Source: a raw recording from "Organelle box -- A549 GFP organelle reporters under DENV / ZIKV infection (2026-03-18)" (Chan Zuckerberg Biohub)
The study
Live A549 human lung adenocarcinoma cells, each well carrying one GFP-tagged organelle marker, were imaged in 3D every 6 h on a spinning-disk confocal in two uninfected wells, one dengue-infected well and one Zika-infected well. The collection pairs organelle reporters with label-free phase through infection.

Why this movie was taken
It is one uninfected control field (well A1) of the MAP4 set, which has 18 control, 9 dengue and 9 Zika fields; nobody chose it for what it shows. Left: GFP-tagged MAP4, a microtubule marker, as the archive's maximum projection, which may not span the whole cell depth; gamma 0.7, fixed contrast, brightest parts can saturate. Right: one plane of phase reconstructed from brightfield. No nuclear, membrane or infection channel is shown. 0.353 µm per pixel. Only four frames, at 0, 6, 12 and 18 h after the first; filming began a few hours after virus was added to the infected wells. Cells can move, divide or detach unseen between frames. Bleaching, drift and focus are not corrected. Fields of one well may overlap and are not independent replicates.

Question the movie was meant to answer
Without virus, how do the microtubule marker, cell shape and cell number look over 18 h, as a baseline for the infected wells?

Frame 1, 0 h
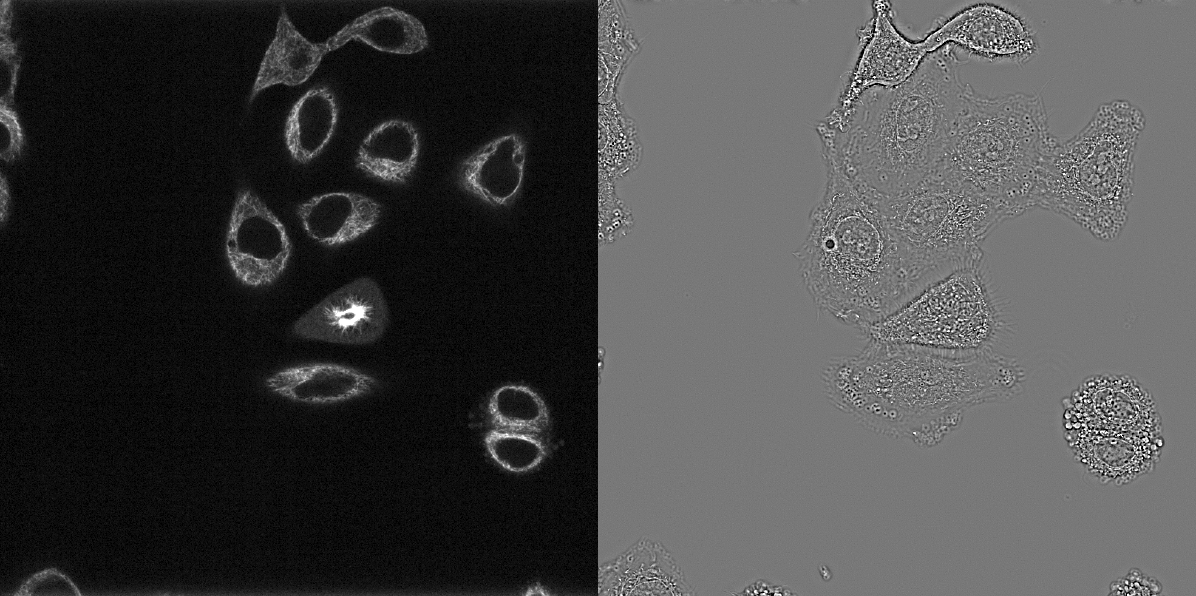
These A549 cells are lung epithelial tumour cells that spread, crawl and divide on the substrate. Their microtubules support shape, carry organelles and are rebuilt into a spindle at each division. MAP4 binds along microtubules and stabilises them, so its GFP signal reports the polymer, plus some unbound protein. The 18 h series will show how much this system changes through growth and movement alone, before any change in infected wells is blamed on virus.

The culture is sparse and proliferating: about eleven cells lie inside the field, with more at its edges and open space to grow into. Most are in interphase, with MAP4 filaments wrapped around a dark nucleus and often denser on one side. Phase shows their thin lamellae reaching well beyond this signal, but the projection may miss the basal layer, so peripheral microtubules cannot be called absent.

One cell is in mitosis, probably prometaphase or metaphase: its interphase network is gone, MAP4 is concentrated in a brilliant radial array, and the rest is diffuse in the cytoplasm. Its dark centre may be chromosomes or a spindle viewed obliquely. Two closely apposed, rounded, blebbing cells may be sisters that have not spread, but each already has a complete network around a full-sized nucleus, so how recently they divided is unclear. The pair joined by a thin bridge could be sisters or simply touching neighbours.

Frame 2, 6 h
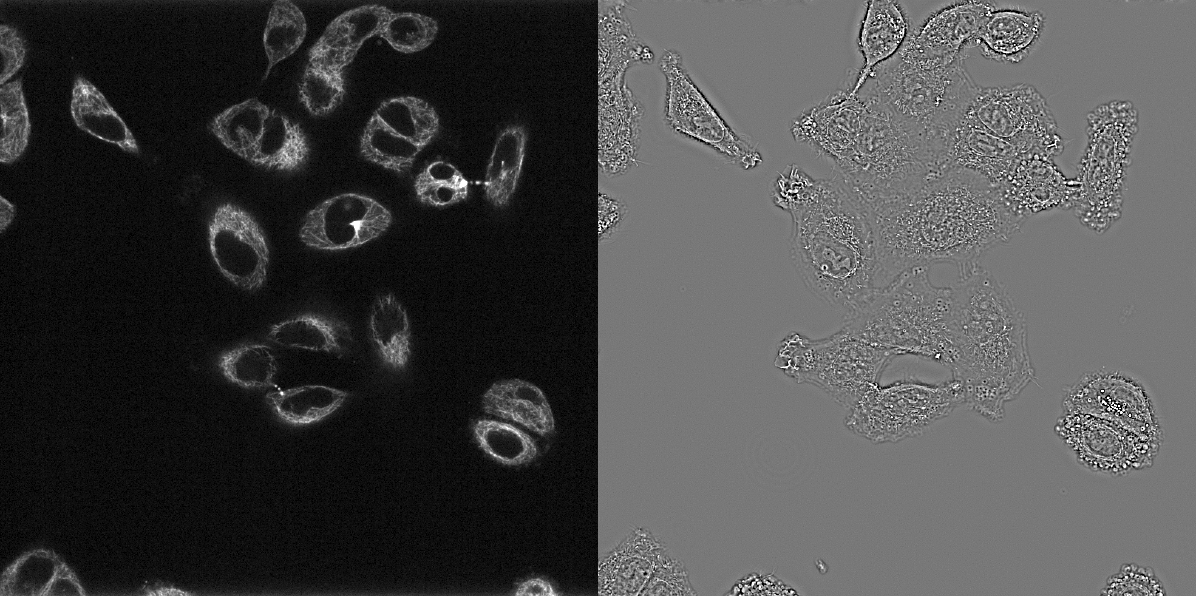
Division dominates this interval: about eleven cells have become about nineteen, partly through arrivals such as the elongated cell now crawling in open space. The mitotic cell has completed division unseen. It and its neighbour below are replaced by four interphase cells, so the neighbour probably divided too. Two of these share a beaded, MAP4-rich bridge, as does a pair where one cell stood at the cluster's right; such bridges are probably microtubule bundles left from the spindle midzone, awaiting abscission. Other single cells have become close pairs, although binucleate cells are possible. If all are daughters, about seven of eleven cells divided within 6 h, well above the quarter or so expected of cells that cycle in about a day, so partial synchrony among related neighbours is plausible, though chance in one small field remains possible.

One small bridged cell has two nucleus-like voids, perhaps a split or lobed nucleus after faulty segregation. In the central cell, sparse microtubules converge on a brilliant focus indenting the nucleus, probably a centrosome in early prophase, though a stable bundle is possible. The blebbing pair has fewer blebs, but its outline has not spread while the new daughters nearby are already flat, so its roundness need not mean recent division. The cluster's left-edge cell ruffles toward the migrant across a gap of roughly 10 µm. Uninfected cells alone therefore produce striking MAP4 rearrangements.

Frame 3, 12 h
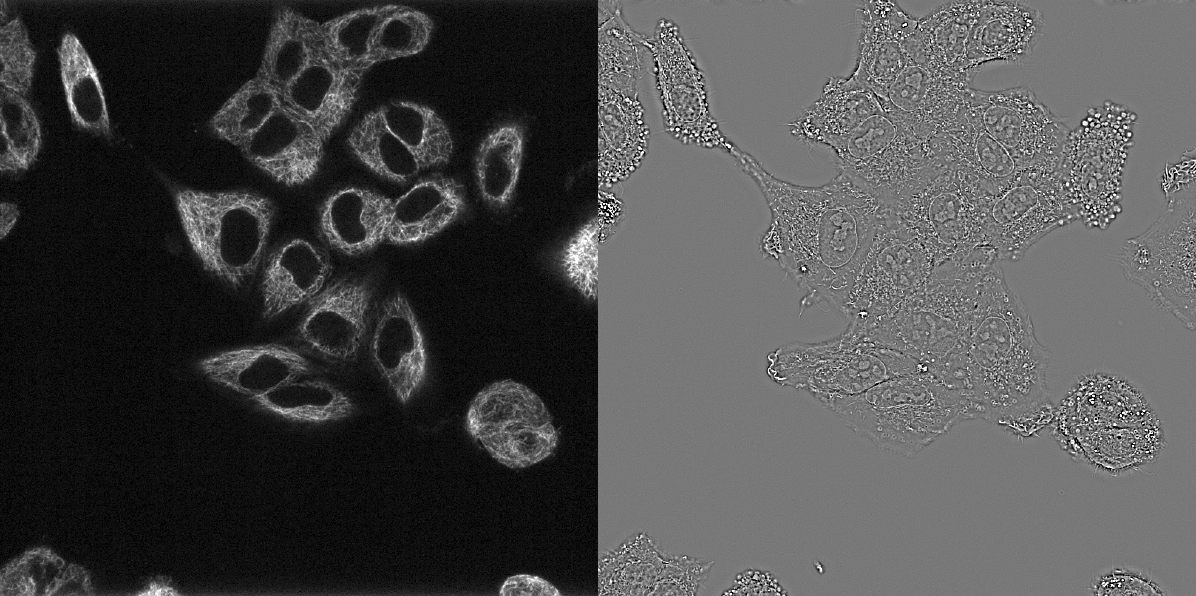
The culture has moved from a burst of division into post-mitotic spreading: about nineteen cells have become about twenty, and no spindle is visible. Both MAP4-rich bridges are gone, so abscission has probably finished; in one HeLa study it took about an hour (PMC9730121). The paired cells show fuller interphase networks. MAP4-filled area grew by about half while the area covered in phase grew by only about a sixth. A similar MAP4 step occurs at this time in the other wells, so part of it may come from the depth sampled rather than new polymer. The small bridged cell has probably flattened and now shows one main nucleus, which favours a transiently lobed nucleus after mitosis over lasting faulty segregation.

The cell with the brilliant focus has apparently been replaced by two interphase cells, supporting the prophase reading, although the division went unseen. Their nuclei are still indented beside dense MAP4, so indentation alone does not mark mitosis.

Spreading lamellae have closed the gap in the lower cluster, making a more continuous sheet. The cell at its left edge has drawn out a process, faintly MAP4-positive, that already meets the elongated migrant in phase. A ruffled extension also links the rounded pair to the cluster, and a large, MAP4-bright cell has entered at the right. In the rounded pair, filaments now cover the nuclei, perhaps because the projection samples a different depth.

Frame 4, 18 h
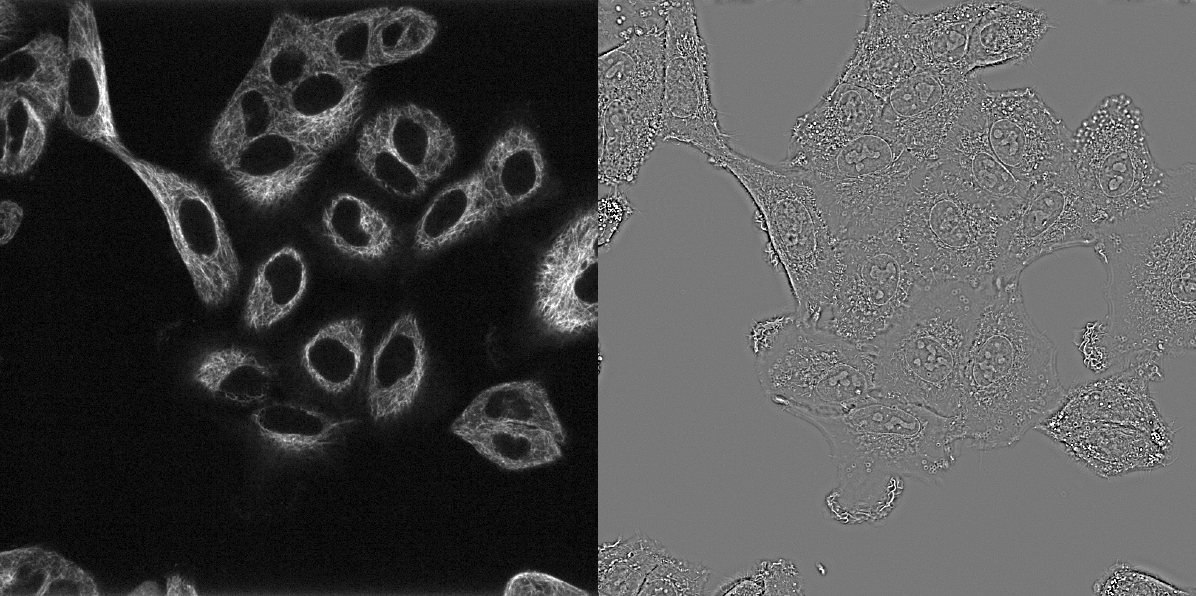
The culture is spreading and connecting rather than multiplying: about twenty cells persist and no spindle is visible, so most of the growth came in the first 6 h. The cell at the cluster's left edge has elongated sharply, its MAP4 outline going from about 1.5 to nearly 3 times as long as wide. Its contact with the migrant, present at 12 h as a thin process, is now a broad, MAP4-filled arm, and the migrant also touches cells behind it. MAP4-labelled microtubules run lengthwise through both, probably because tension and polarity align the network, though touching membranes need not mean shared cytoplasm.

The vesicle-rich or blebbing cell at the right has flattened against its neighbour, though vesicles persist along its free edge. The rounded pair has become angular, with a taut point attached to the cluster and nuclear voids visible again, which favours rounding and sampling depth as the reason filaments covered them. The large cell at the right, with its dense radial network, has spread inward until its thin lamella meets both the cluster and this pair, so once-separate cells are joining one sheet.

Below, a cell extends a ruffled, MAP4-poor protrusion, probably actin-driven. Its neighbour's network looks patchy, yet phase shows it intact and well spread, so thinning out of the projection is likelier than depolymerisation. Virus-free cells therefore vary widely in network shape and brightness.

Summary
A549 cells use microtubules to support shape, arrange organelles and separate chromosomes, and MAP4-GFP follows that polymer as it switches between an interphase network and a spindle. At 0 h about eleven cells lay in a sparse culture. One was mitotic, with MAP4 gathered into a brilliant radial array, and a rounded, blebbing pair, perhaps sisters, had not spread.

By 6 h there were about nineteen cells, through divisions that went unseen and some arrivals. Beaded MAP4-rich bridges, probably midzone remnants, joined two pairs, and another cell held a brilliant focus against its nucleus, perhaps in early prophase. By 12 h the bridges were gone, probably through abscission, and two interphase cells had apparently replaced the focus-bearing cell. Numbers then held near twenty through 18 h while lamellae spread and joined the cells into a more continuous sheet, which a large newcomer and the formerly isolated pair also came to touch. At the cluster's left edge a cell met a migrant by 12 h and had lengthened toward it by 18 h, with microtubules aligned along both.

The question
The movie answers partly. Without virus, most cells keep a filamentous MAP4 network around a dark nucleus in all four frames, while density, brightness and shape vary widely. Mitosis (0 h), bridges and a bright focus (6 h), and patchy or nucleus-covering networks (18 h and 12 h) all arise without infection. Cells become more spread and connected: phase cover rises from roughly 37% to 61% of the field and MAP4-filled area from about 10% to 25%. The MAP4 step between 6 and 12 h recurs in the control and infected fields compared, so it is not a virus effect and may partly reflect sampling depth. Counts go from about eleven to nineteen, twenty and twenty, with no obvious cell loss. They are approximate because cells cross the edges and some close nuclear pairs may be binucleate cells. One field with 6 h gaps cannot give division or death rates, and the projection may miss peripheral microtubules. The other control fields, and the second well, are needed for a range.

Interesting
The mitotic cell at 0 h keeps an angular outline with fine edge fibres, instead of becoming a sphere. Mitotic cells in another field of this well do round up, so this is not a fixed habit of the line. Adhesion or neighbours may limit mitotic rounding, or rounding was still under way. Moderately sure of the shape, unsure of the cause; minute-scale imaging with DNA and actin labels, on weaker adhesive substrates, would test it.

Growth is concentrated before 6 h, then nearly stops although open space remains. The three other control fields compared show no early burst of this size, and late mitotic figures or bridges still appear at 12 and 18 h in the same well and the second control well. That argues against culture-wide synchrony after plating or medium change, or a general arrest by phototoxicity, and favours chance or synchrony within one small group of related cells. Low confidence from few fields; count all control fields and add a cell-cycle reporter.

Dense MAP4 sits beside an indented nucleus at 6 h, in the two cells that probably descend from that one at 12 h, and clearly in one of them at 18 h. Microtubules around the centrosome may press on the nucleus, or the nucleus may be lobed after mitosis; lasting at least 6 h makes a brief mitotic effect less likely. In flat HeLa cells, centrosomal microtubules build up only in the last quarter hour or so before the nuclear envelope opens (PMC5778756), so the brilliant focus and the lasting indentation may have different causes. Moderately sure of the association; stain for pericentrin and lamin, then briefly depolymerise microtubules or inhibit dynein and see whether the indentation relaxes.

